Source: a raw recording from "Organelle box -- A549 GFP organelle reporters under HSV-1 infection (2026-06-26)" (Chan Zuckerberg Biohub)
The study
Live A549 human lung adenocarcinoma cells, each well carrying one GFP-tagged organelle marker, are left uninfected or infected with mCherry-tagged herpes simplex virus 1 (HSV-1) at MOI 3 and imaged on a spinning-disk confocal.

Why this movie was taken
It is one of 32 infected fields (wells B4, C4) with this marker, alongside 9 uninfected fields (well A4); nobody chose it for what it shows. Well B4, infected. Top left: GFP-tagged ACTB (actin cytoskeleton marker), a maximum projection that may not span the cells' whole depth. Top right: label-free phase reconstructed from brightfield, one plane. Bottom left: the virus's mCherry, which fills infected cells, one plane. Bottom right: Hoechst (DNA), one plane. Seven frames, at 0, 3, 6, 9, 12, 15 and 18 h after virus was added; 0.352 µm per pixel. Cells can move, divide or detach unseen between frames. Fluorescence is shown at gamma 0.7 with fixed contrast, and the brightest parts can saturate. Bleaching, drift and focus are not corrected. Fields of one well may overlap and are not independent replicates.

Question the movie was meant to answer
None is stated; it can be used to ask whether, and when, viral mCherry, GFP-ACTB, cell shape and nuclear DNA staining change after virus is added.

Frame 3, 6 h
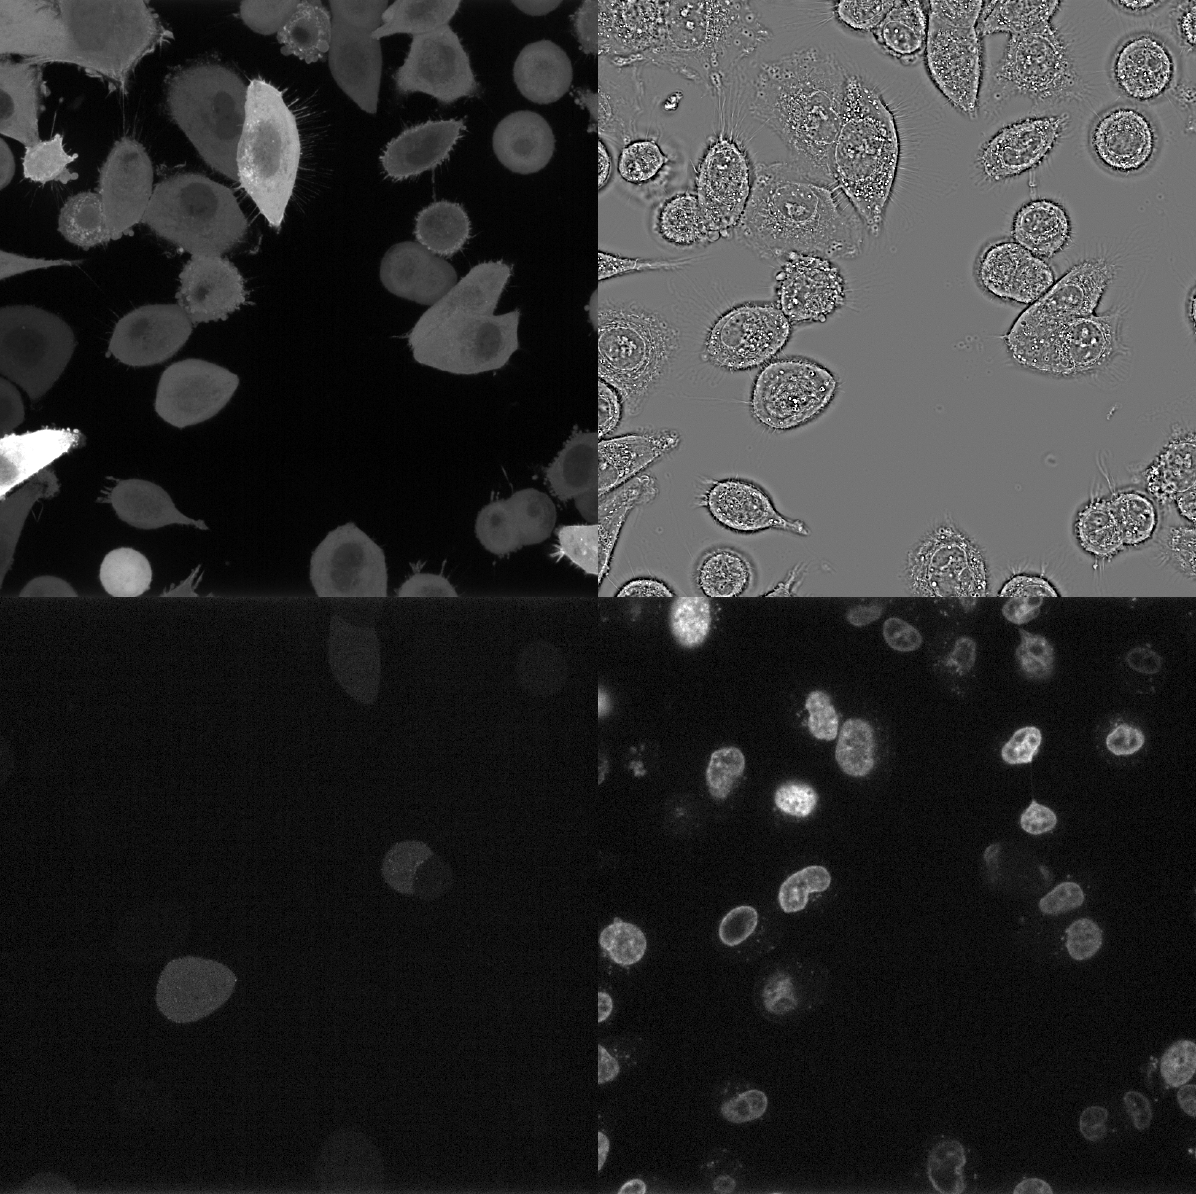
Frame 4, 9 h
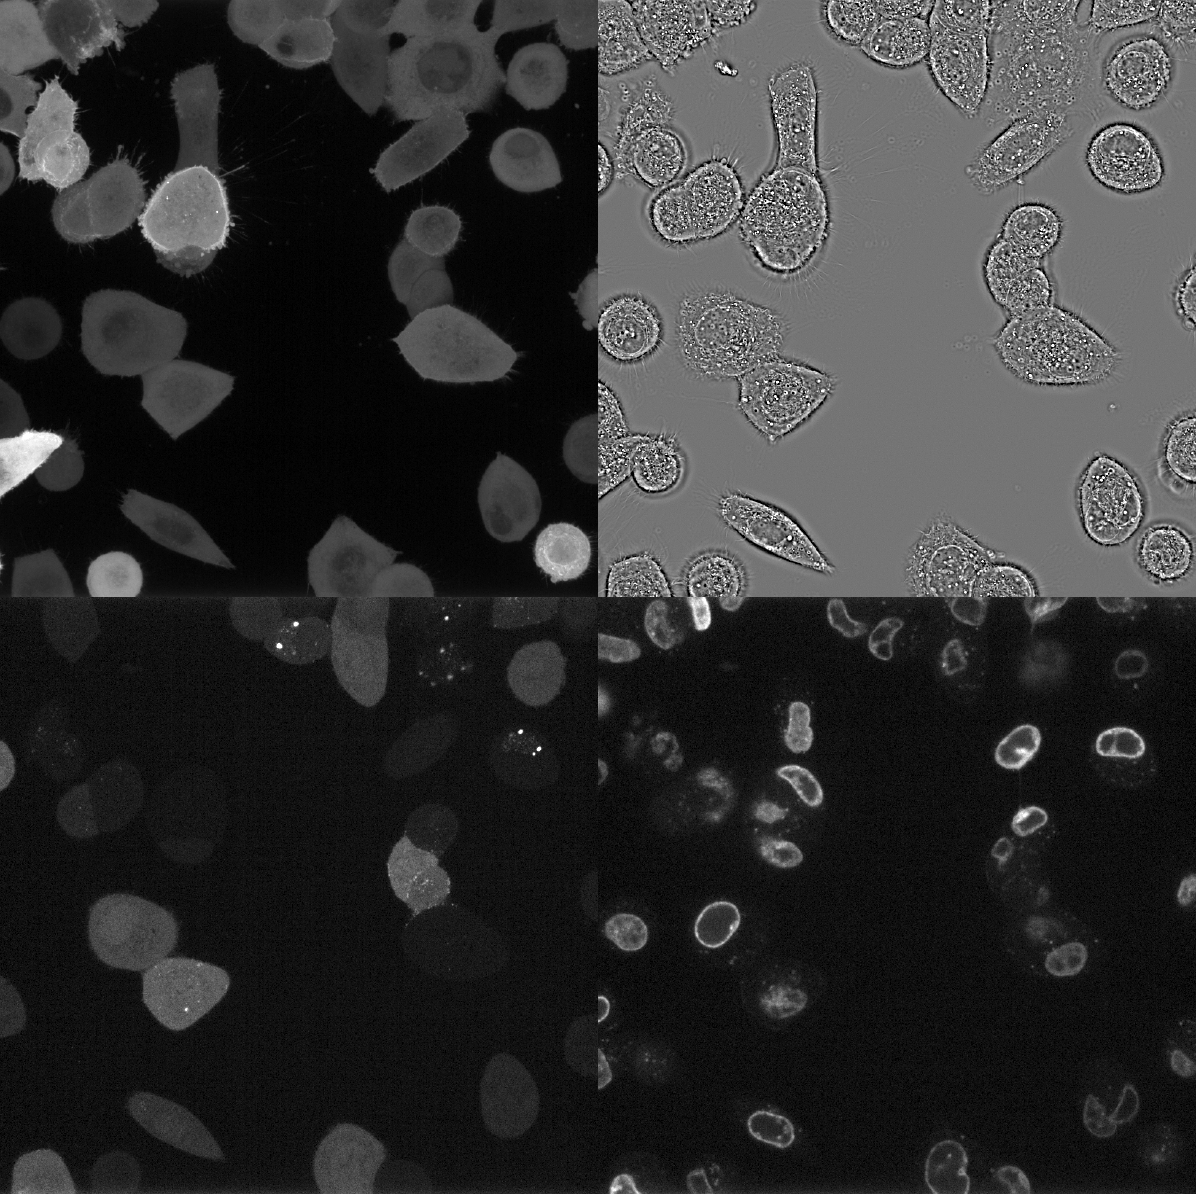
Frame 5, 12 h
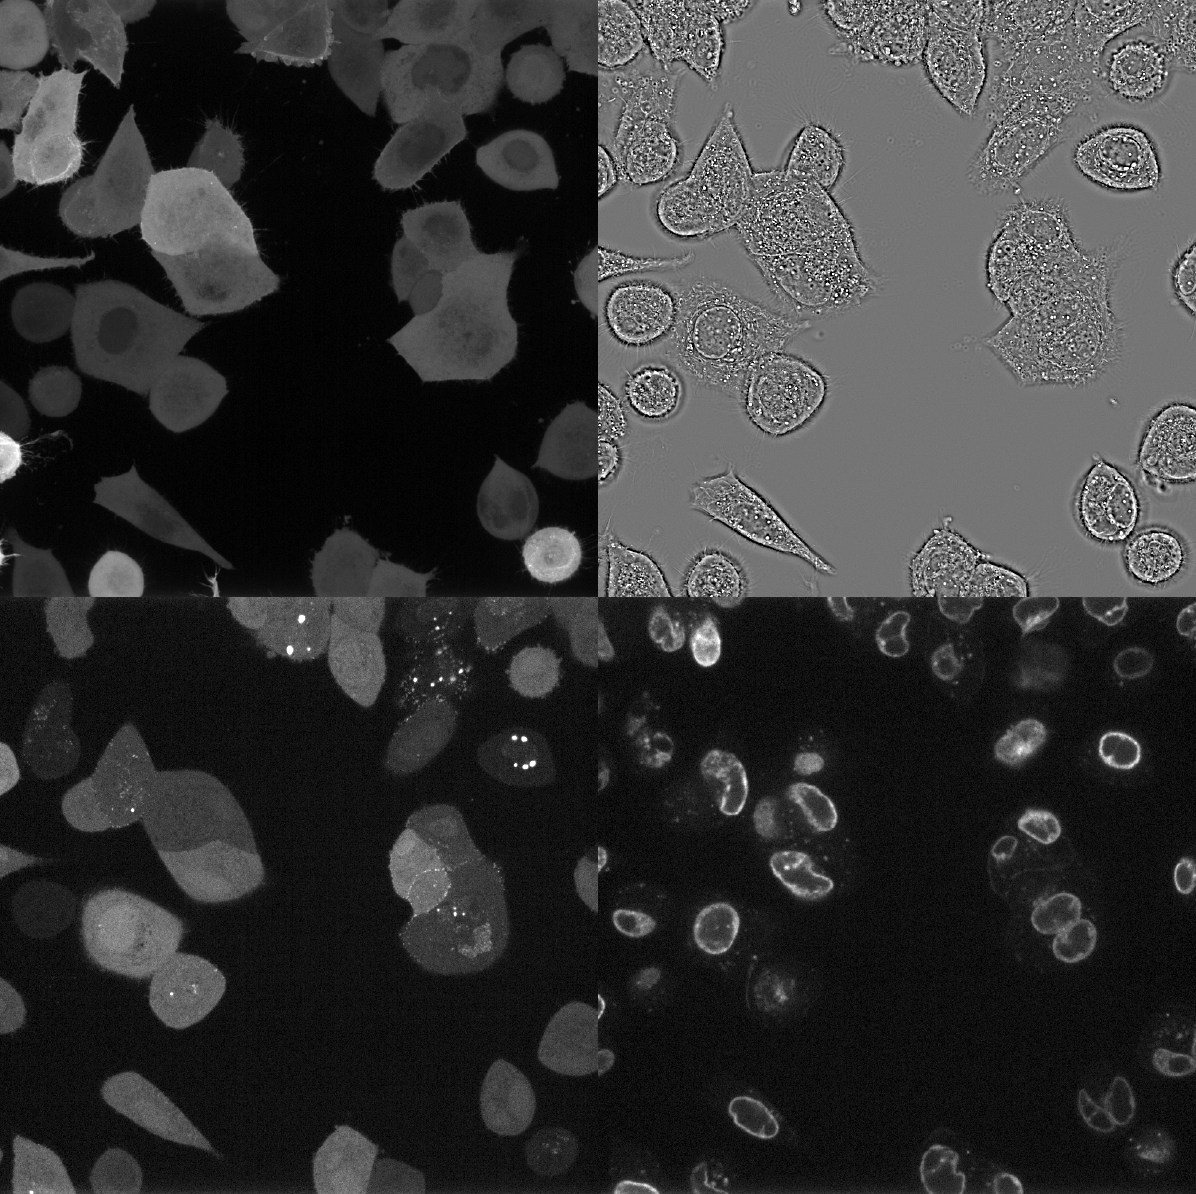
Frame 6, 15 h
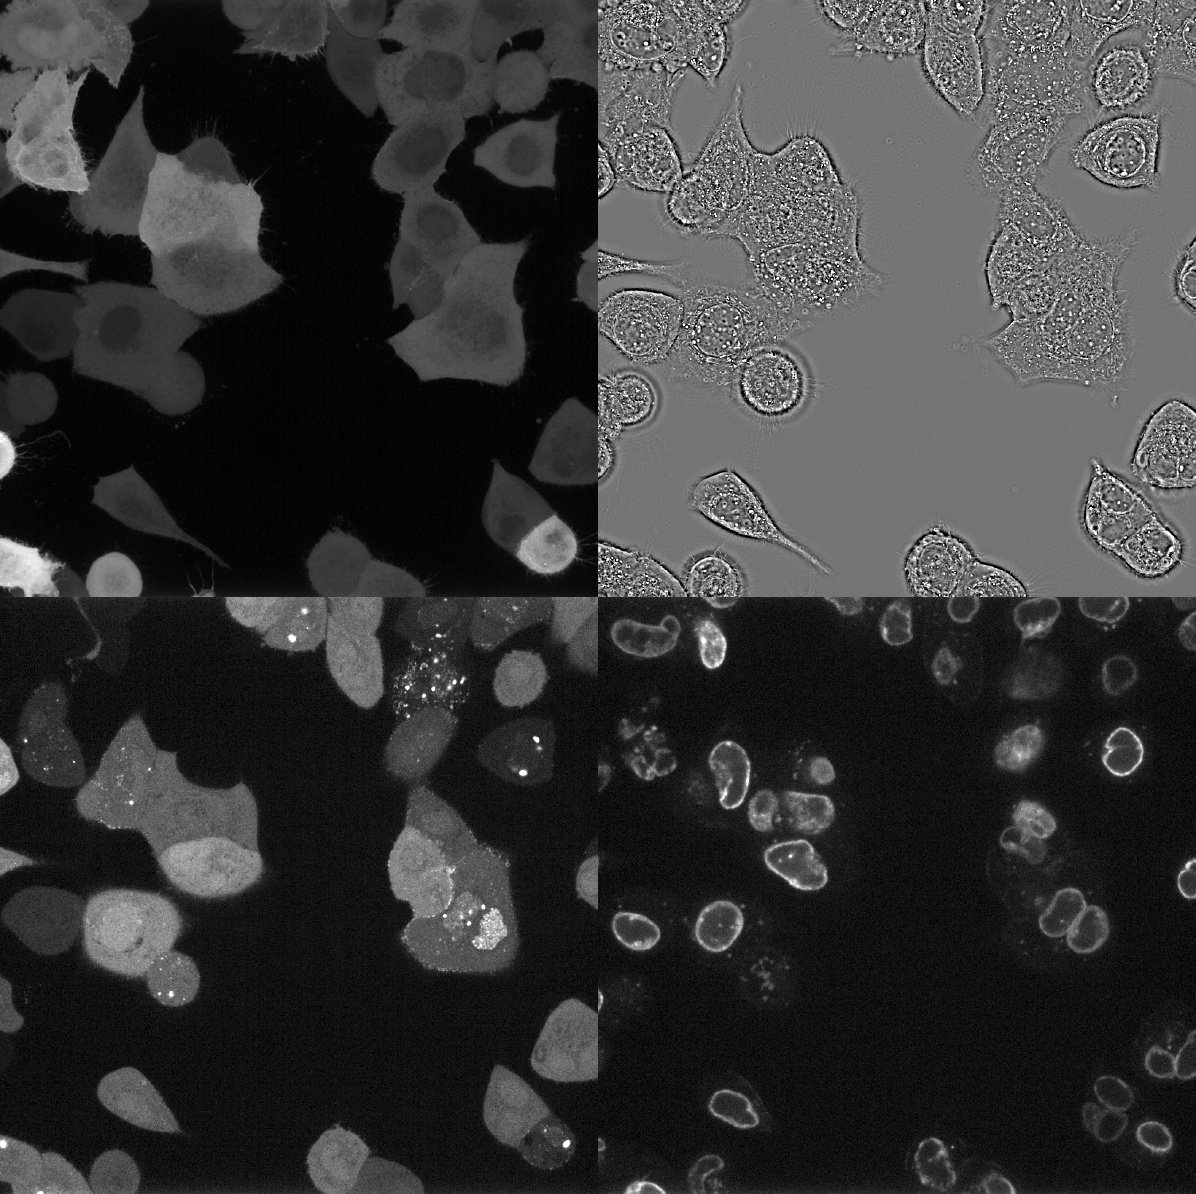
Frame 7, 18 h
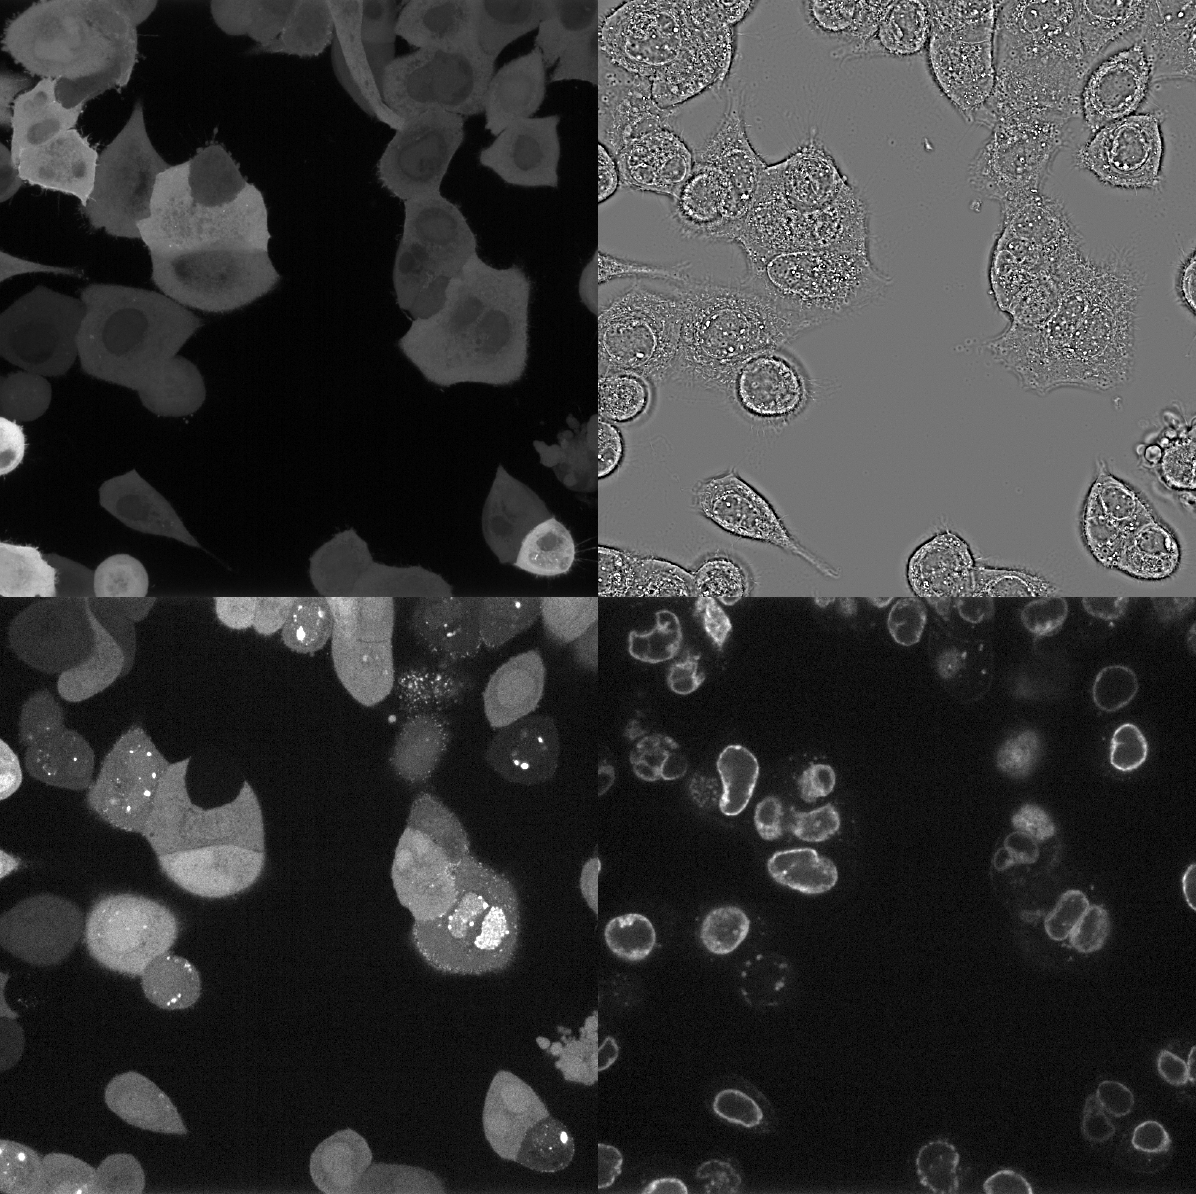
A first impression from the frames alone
Two neighbouring nuclei, apparently in one cell, fill with granular mCherry one after the other. Frames: at 12 h one nucleus holds a granular patch and the other only bright dots. At 15 h the first is strong and the second has a fainter patch. At 18 h both are bright, each inside its DNA-poor interior bounded by a Hoechst rim. Most other infected cells in the field show smooth diffuse mCherry instead. Knowledge: HSV-1 replicates and assembles capsids in nuclei, and replication compartments displace chromatin. Inference: nuclei sharing one cytoplasm may progress independently, for instance because they received different numbers of viral genomes, and the reporter may be recruited to a late nuclear compartment. A single plane could exaggerate the lag, and shared cytoplasm is not proven.

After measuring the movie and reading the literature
Two touching nuclei gain viral signal unequally
In one herpes-infected cell that appears to hold two touching nuclei, grainy red viral fluorescence built up inside both, but one was ahead by about one three-hour frame and stayed brighter; whether they truly share one cell, and why they differ, was not tested.

What could not be tested comes first: there is no membrane marker, no mCherry stack in depth and no label for viral genomes. So a shared cytoplasm, a difference in whole nuclear volume, and any cause remain unproven. The claim concerns one pair of nuclei; of three pairs measured, one was strongly unequal.

HSV-1 copies its DNA inside the nucleus and pushes host chromatin to the rim; many infected nuclei here become Hoechst rings. In one spread cell two touching rings fill with granular mCherry at different rates, and this is real in the pixels. At 9 h neither stands out. At 12 h the right nucleus (N2) has a patch inside its rim, avoiding chromatin (correlation -0.58), while the left (N1) has dots and a faint patch: 63% against 22% of area above threshold. Median excess over cytoplasm is 3.0-fold higher in N2 at 15 h and at least 2.0-fold at 18 h, where N2 partly saturates. Summed excess at 12 h, which counts N1's dots, differs only 1.27-fold. N1 runs about one frame behind; 'both, out of step' fits better than 'one after the other'.

One cell? No visible mCherry or GFP step runs between the nuclei, unlike the border with the left neighbour, and GFP was similar on both sides from 0 h. But mCherry is lower on the east side, beside N2 (0.103 against 0.222-0.258 at 18 h), a cleft separates two lobes at 6 h, and other cells lose their borders during the movies. Sister cells or fusion remain live rivals, and fusion would make unequal starts unsurprising.

Could the imaging have made it? mCherry and Hoechst are single planes, and N1 was out of focus at 9 h. Both rims are sharp at 12 and 15 h and the order lasts three frames, so focus probably exaggerates the lag rather than creating it. GFP is a projection and could hide a boundary lying obliquely. Three-hour sampling makes the lag coarse.

The patch's identity is unknown. The record does not name the tagged protein; a replication or assembly compartment is likely, and aggregation of a capsid fusion is a published alternative. Separate progress per nucleus is an inference; genome number was not measured.

No measured repeat was found in three other infected movies; the uninfected control has no mCherry. Two comparison pairs gave ratios of 0.87-1.24 against 1.46-1.65. Nearest known work describes unequal compartments within one cell (PMC6546242) and asynchrony between cells. I found no report on paired nuclei, but two key papers could not be opened. This is a single suggestive example.

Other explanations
1. Two apposed (sister) cells, or two cells that fused during the movie (about 30%). For: a cleft between two lobes at 6 h, gone at 9 h; boundaries vanish elsewhere, e.g. B4_10 at 15-18 h and C4_10 at 12-15 h; uneven east-side mCherry. Against: matched GFP from 0 h and no visible step at 12-18 h. Fusion would give unequal starts trivially.
2. Single-plane sampling as the whole cause (about 15%; likely contributes). For: N1 out of focus at 9 h; GFP darkening is weaker over N1 until 18 h, so depth or thickness differs. Against: both rims sharp and areas similar at 12 and 15 h; order kept for three frames. A z-stack of mCherry does not exist.
3. On the nature of the patch: aggregation of a fluorescent capsid fusion instead of a replication compartment (about 35%; compatible with the lag). For: nuclear globules in many cells; known for some VP26 fusions. Against: it broadly fills the Hoechst-poor interior. The tagged protein is not stated.
4. Saturation, drift or bleed-through (<5%): saturation shrinks the contrast; mCherry and Hoechst outlines fit.

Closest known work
Nearest opened: PMC6546242 (passages), review: few genomes start compartments, and replication compartments in one cell differ in size and shape. Left as new: one example of a difference between two nuclei that may share a cell.
PMC5161387 (opened): mCherry level tracks number of genomes initiating infection, per cell, not per nucleus.
PMC7948757 (opened): asynchronous infection between cells at one hour, MOI 3.
PMC6570482 (opened): ICP4 moves from diffuse to nuclear foci to cytoplasm; about 100-fold variation between cells.
PMC5378911 (opened): chromatin at the rim and VP5 in DNA-poor regions; same nuclear layout, no paired nuclei in passages read.
PMC3432071, PMC4664988 (opened): nuclear aggregates of fluorescent VP26 fusions; no paired nuclei in passages read.
PMC3269065, PMC3079281 (not in the open collection): not checked.

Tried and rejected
- Comparison pairs, chosen by eye: 2 measured, both smooth mCherry: ratios 0.87 and 0.91 (main field), 1.24 and 1.17 (C4_10) at 15 and 18 h. Thus large asymmetry in 1 of 3 pairs. Their shared cytoplasm is unproven too; the C4_10 pair shows a faint line at 12 h.
- Not measured: a C4_10 cell whose mCherry boundary vanishes between 12 and 15 h, with globules near one nucleus and the other out of focus, and a similar B4_10 cell. They suggest merging can produce unequal nuclei.
- C4_14 pair with globules rejected: an mCherry step separates two cells at 9 h.
- Nucleus/cytoplasm screen: N2 is 2.98 at 15 h (field median 1.16), but 11 entries in the top list rank above it, some of them dim or clipped nuclei. High nuclear signal is not unique.
- Texture screen: focal 0.13-0.15, median 0.060 of 182 nucleus measurements; globular nuclei score higher.
- Searches on binucleate or multinucleate HSV cells found no match; limited to open titles and abstracts.

